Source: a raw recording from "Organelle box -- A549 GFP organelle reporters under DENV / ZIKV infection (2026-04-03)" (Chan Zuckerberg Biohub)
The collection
Live A549 human lung adenocarcinoma cells, each well carrying one GFP-tagged organelle marker, were imaged in 3D every 6 h on a spinning-disk confocal as uninfected controls (two wells) or with Dengue or Zika virus, so that organelle markers can be followed over time across conditions. With this marker there are 17 uninfected, 9 Dengue and 9 Zika fields; fields of one well may overlap and are not independent replicates.

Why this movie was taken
It is one uninfected control field, from well A3; nobody chose it for what it shows. Left panel: GFP-tagged PNPLA2, a lipid droplet marker, as a maximum projection that may not span the cells' whole depth, reduced in size, gamma 0.7, contrast fixed across the movies; the brightest parts can saturate. Right panel: the same field in label-free phase, one plane, reconstructed from brightfield. There is no nuclear or membrane label. Only 4 frames, at 0, 6, 12 and 18 h after the first; 0.352 µm per pixel. Cells can move, divide or detach unseen between frames. Bleaching, drift and focus are not corrected.

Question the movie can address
Without virus, do the PNPLA2-GFP signal (level, distribution, cell-to-cell variation) and the cells' number, shape and arrangement change or stay the same over 18 h?

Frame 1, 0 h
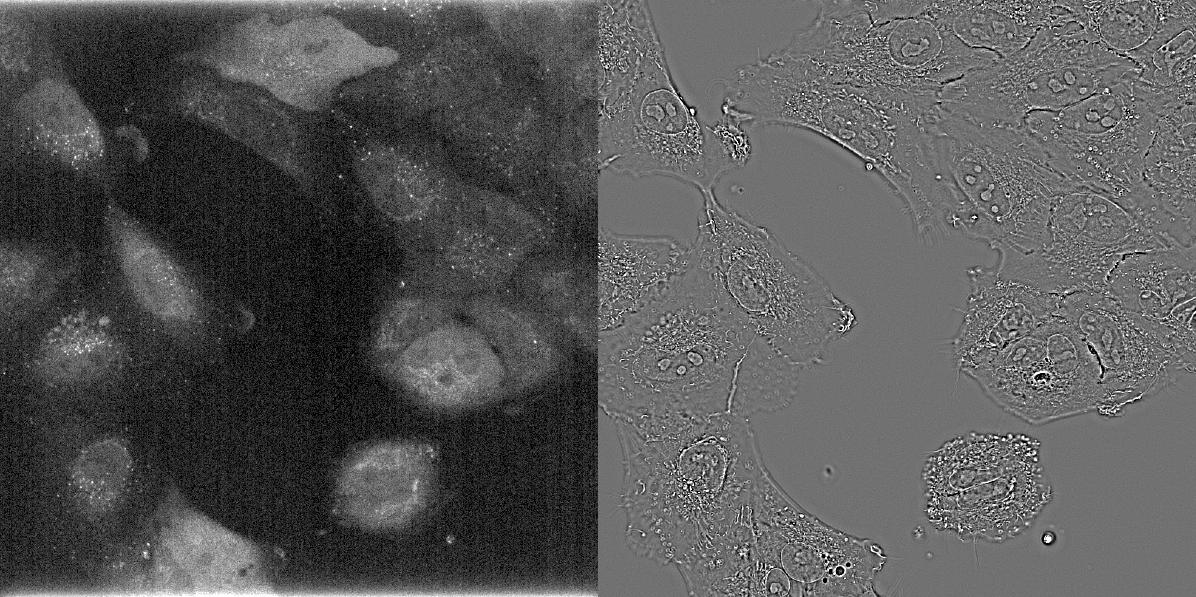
These A549 lung adenocarcinoma cells store fatty acids as triglyceride in lipid droplets, and PNPLA2 (ATGL) makes the first cut when that store is mobilised. In other work, the lipase is found in cytosol and on droplets, reaching them through ER exit sites (PMC7240967); ABHD5 activates it, and G0S2 and HILPDA restrain it (PMC6439276), so its location hints at lipid handling without measuring lipolysis. Flaviviruses such as Dengue exploit droplets and their fatty acids; this uninfected field shows how much marker and cells vary without virus.

At the start, the cells form a spread, sub-confluent epithelial sheet around open substrate, with thin lamellae and distinct nucleoli in phase. PNPLA2-GFP differs strongly between neighbours: some cells carry a bright, mostly diffuse pool, others are dim with fine puncta, probably droplet-associated enzyme. In the bright, flat upper cell the diffuse signal covers the nucleus but dips at the nucleolus, so much of it is probably soluble fusion protein or freed tag. One cell on the left has fine puncta beside its nucleus and, further out, rounder bodies about 3 µm wide that match round bodies in phase; these could be large droplets or other lipid-rich vesicles.

In the right-hand cluster, a bright cell excludes GFP from a dark-rimmed body, probably a vacuole. Below it, an isolated, compact, granular cell already holds two elongated nuclei lying side by side, with brighter marker flanking the pair. It is probably two sister cells just after mitosis, beginning to respread, though a binucleate cell is possible.

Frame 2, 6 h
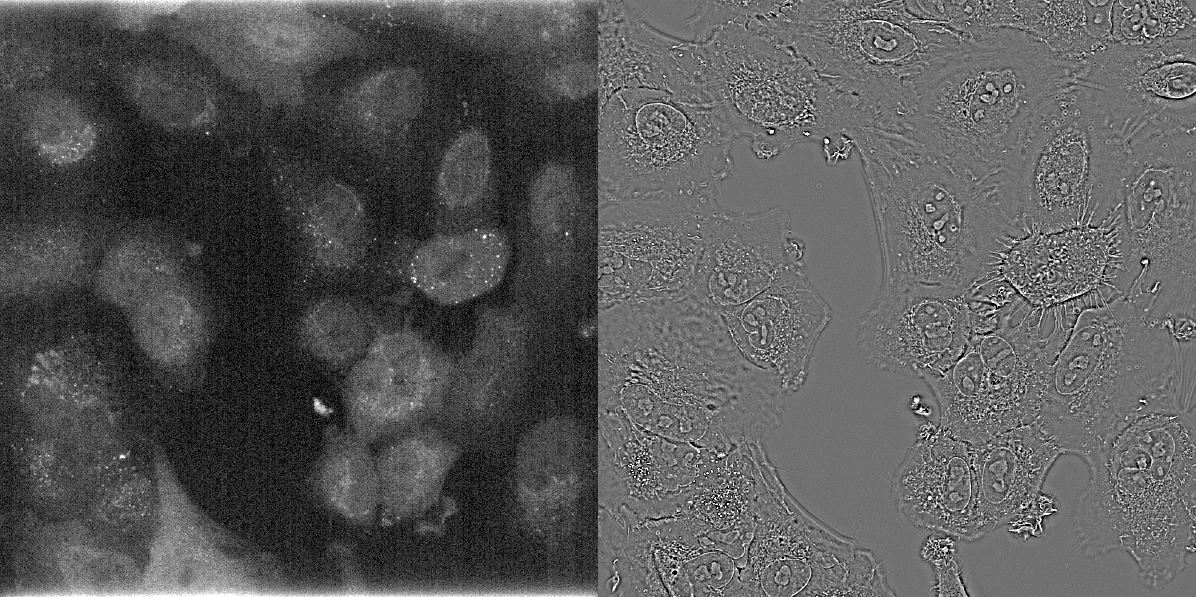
The uninfected cells are growing and migrating: they have spread over much of the open substrate, roughly halving it, and now crowd the right-hand cluster. The compact, isolated cell that already held two nuclei is now two flattened cells with similar PNPLA2-GFP, so its division is complete and it was not dying. A second pair replaces the elongated cell on the left, probably another division, though the 6 h gap hides it.

In the right-hand sheet, a cell has drawn in its edges, leaving radial retraction fibres, and shows no clear nucleus in phase. A dark bar across its diffuse GFP, about a third dimmer than the flanking cytoplasm, fits a metaphase plate excluding the protein, so it is probably mitotic. Most of its bright puncta lie in the outer half of the cell, perhaps droplets displaced by the spindle; rounding also thickens the cell, so brightness need not mean more enzyme. A dim, punctate cell lay near this site before, which fits that reading.

The left-hand cell region keeps its larger round bodies, and diffuse signal still varies between neighbours. The bright fragment beside the cluster matches refractile debris, not a droplet store.

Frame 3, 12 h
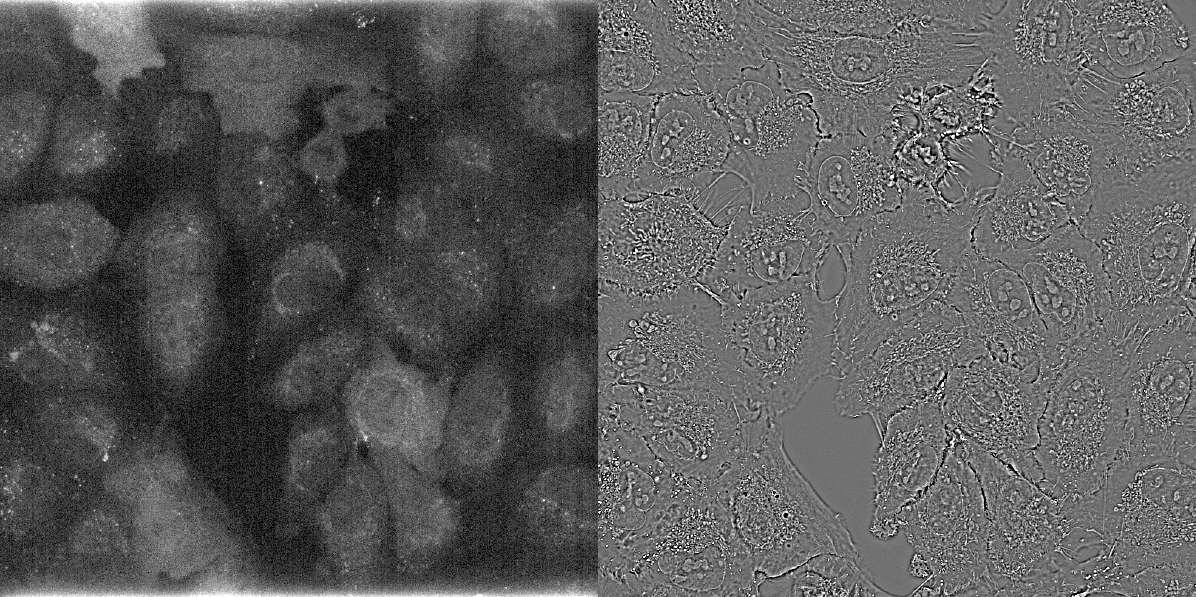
The uninfected sheet is approaching confluence as cells keep dividing, spreading and migrating, leaving only a small wedge of open substrate. Where the probable metaphase cell sat, two flattened, nucleated cells now lie side by side, as expected if it divided. Both are dimmer than that cell, back near the level seen at this site before rounding, consistent with rounding having concentrated PNPLA2-GFP in a thicker body.

Near the top, two small, touching cells with ruffled edges and nearly equal diffuse marker are probably new daughters respreading. A granular cell on the left has drawn in, leaving retraction fibres, and shows no clear nucleus, so it may be entering mitosis.

Upper flat cells meet dimmer neighbours at sharp steps in PNPLA2-GFP, which favours unequal expression over thickness alone. One central cell holds the marker in crescents beside its nucleus, perhaps ER or other perinuclear membrane rather than droplets. The left-hand region keeps its larger round bodies, which again match round bodies in phase. Elsewhere the brightest puncta are thinning out: per unit of cell area they have fallen to about a third of their starting density, while typical signal over the cells is unchanged. The droplet-associated pool may be shrinking or being shared among more cells, although focus and cell height could also lower detection.

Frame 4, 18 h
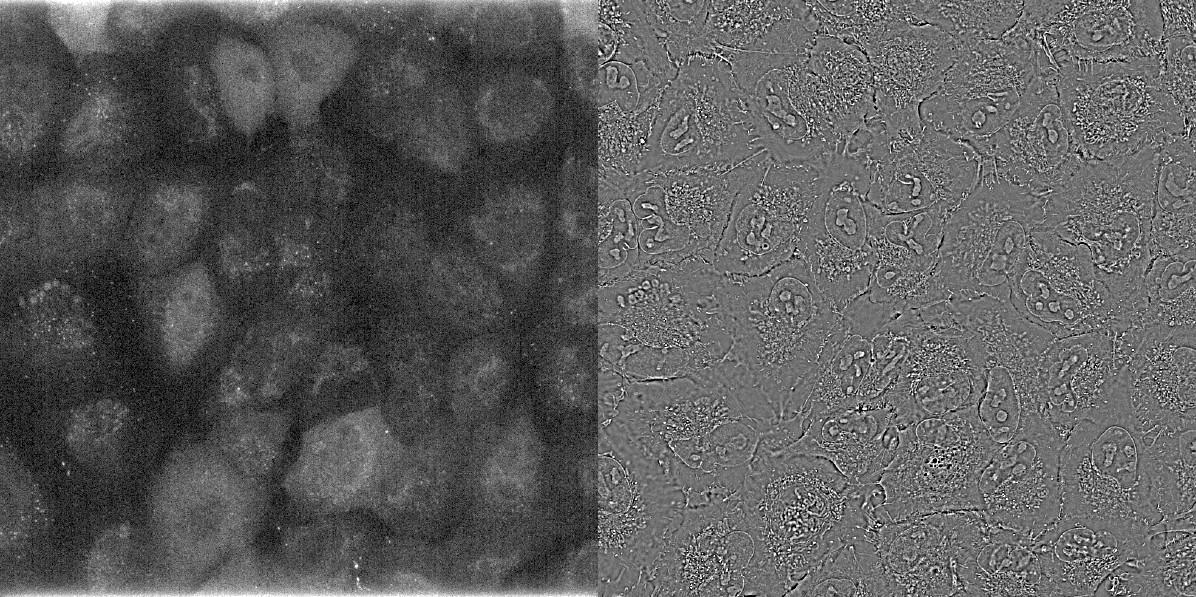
The uninfected sheet has become essentially confluent: cells have migrated and spread over the last open wedge, and countable nuclei have risen from about 25 at the start to about 46. Where the granular cell on the left had drawn in, two nuclei now lie side by side under slightly dimmer marker, supporting mitosis. Near the ruffled upper pair, two nucleated cells have flattened, as expected of respreading daughters. The broad, flat upper cell has given way to two compact cells with comparable PNPLA2-GFP, probably another division, although crowding makes cell identity uncertain.

The left-hand region still holds its round bodies, about 3 µm wide, matching round bodies in phase. The marker is brightest at their centres rather than as a rim; a projection can fill in a droplet's coated surface, but lysosomes or lamellar bodies also remain possible. The crescents of the central cell are no longer clear there, yet similar perinuclear arcs show in other cells, so this pattern recurs.

Neighbours still range from diffuse to punctate. Over 18 h, typical marker level over the cells held steady, while the brightest cells dimmed and bright puncta fell to about a quarter of their starting density per cell area. Uniform bleaching alone would have dimmed the typical signal too, unless background hid it; dilution among daughters, fewer or smaller droplets, release of enzyme from them, or a change in focus are all possible. Even without virus, variation between cells is large.

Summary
PNPLA2 (ATGL) starts triglyceride breakdown at lipid droplets; from other work, regulators (PMC6439276) and delivery through ER exit sites to the droplet surface (PMC7240967) control its access to the store. Here, uninfected A549 cells went on growing while neighbours kept very different marker patterns. At 0 h they formed a sub-confluent sheet, some with bright diffuse PNPLA2-GFP, others dim and punctate; a compact, isolated cell already held two nuclei and was probably just finishing division. By 6 h cells had spread into open substrate; that cell was two flat cells, a pair had replaced the elongated left-hand cell, and another cell had rounded on retraction fibres with a probable metaphase plate. By 12 h two flatter, dimmer cells occupied that site, and only a small wedge remained open. By 18 h the sheet was essentially confluent, with more closely packed nuclei, and a granular cell drawn in at 12 h had probably divided. One left-hand region kept large round marker-bearing bodies throughout, while bright puncta across the field became sparser. Divisions are inferred across 6 h gaps, and the marker reports where PNPLA2 is, not lipolysis.

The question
Partly answered. Cell number and arrangement clearly changed: open substrate fell from about 28% of the field to 12%, 2% and essentially none, and countable nuclei rose from about 25 to about 46. Migration into the field contributes as well as division. Typical PNPLA2-GFP over the cells stayed level and the mix of diffuse and punctate cells persisted. Two things declined: the brightest cells dimmed by about a quarter, narrowing the spread between cells, and bright puncta fell about fourfold per unit of cell area. The puncta density also fell in all three other control fields measured, from two wells, by roughly two- to fivefold, whereas the brightest cells did not dim consistently there. Uninfected cells therefore lose bright puncta under these conditions, so a fall in an infected well would not by itself show a viral effect. Partial bleaching, focus, thickness, dilution by division and true droplet loss cannot be separated, and the threshold misses puncta that merely dim. These four fields cannot replace a segmented comparison of all controls with virus.

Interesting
1. One left-hand cell region held round bodies about 3 µm wide for 18 h, matching round bodies in phase at 0, 12 and 18 h. A droplet store may persist despite its lipase, perhaps because lipolysis is restrained or storage keeps pace. Unsure these are droplets: the marker peaks at their centres, which a projected droplet coat could produce but so could lysosomes or the multilamellar bodies that A549 cells form in long-term culture (PMC5085087). Test with a neutral-lipid dye, a lysosome dye, single optical sections and a human ATGL inhibitor such as NG-497 (PMC9011347).

2. Bright puncta thin out as the sheet fills, here and in the other control fields, while the typical signal here stays level. Droplets may be consumed or shared out during growth, or the enzyme may leave them; in NIH 3T3 cells droplet number rises in S phase (PMC6469922), so the cell-cycle mix could matter. Fairly sure detectable puncta fall, unsure why. Test with a neutral-lipid dye in sparse and confluent wells, with and without medium change, and fixed focus.

3. Probable sister cells often, but not always, have similar marker levels: the compact and ruffled pairs differ by under 10%, others by about 15 to 30%, against a typical 25 to 30% between neighbours at 18 h. Expression level may be inherited over a division, but this field barely supports it, because lineage was not seen. Test with a nuclear label, imaging every 10 minutes, and sorting bright and dim cells for regrowth.

4. The probable metaphase cell at 6 h carries about 17 of 24 bright puncta in its outer half, where 12 would be expected by area. The spindle may exclude droplets, which could affect how the store is shared between daughters. Low confidence from one projected cell. Test in 3D with droplet, DNA and tubulin labels, counting droplets in both daughters.

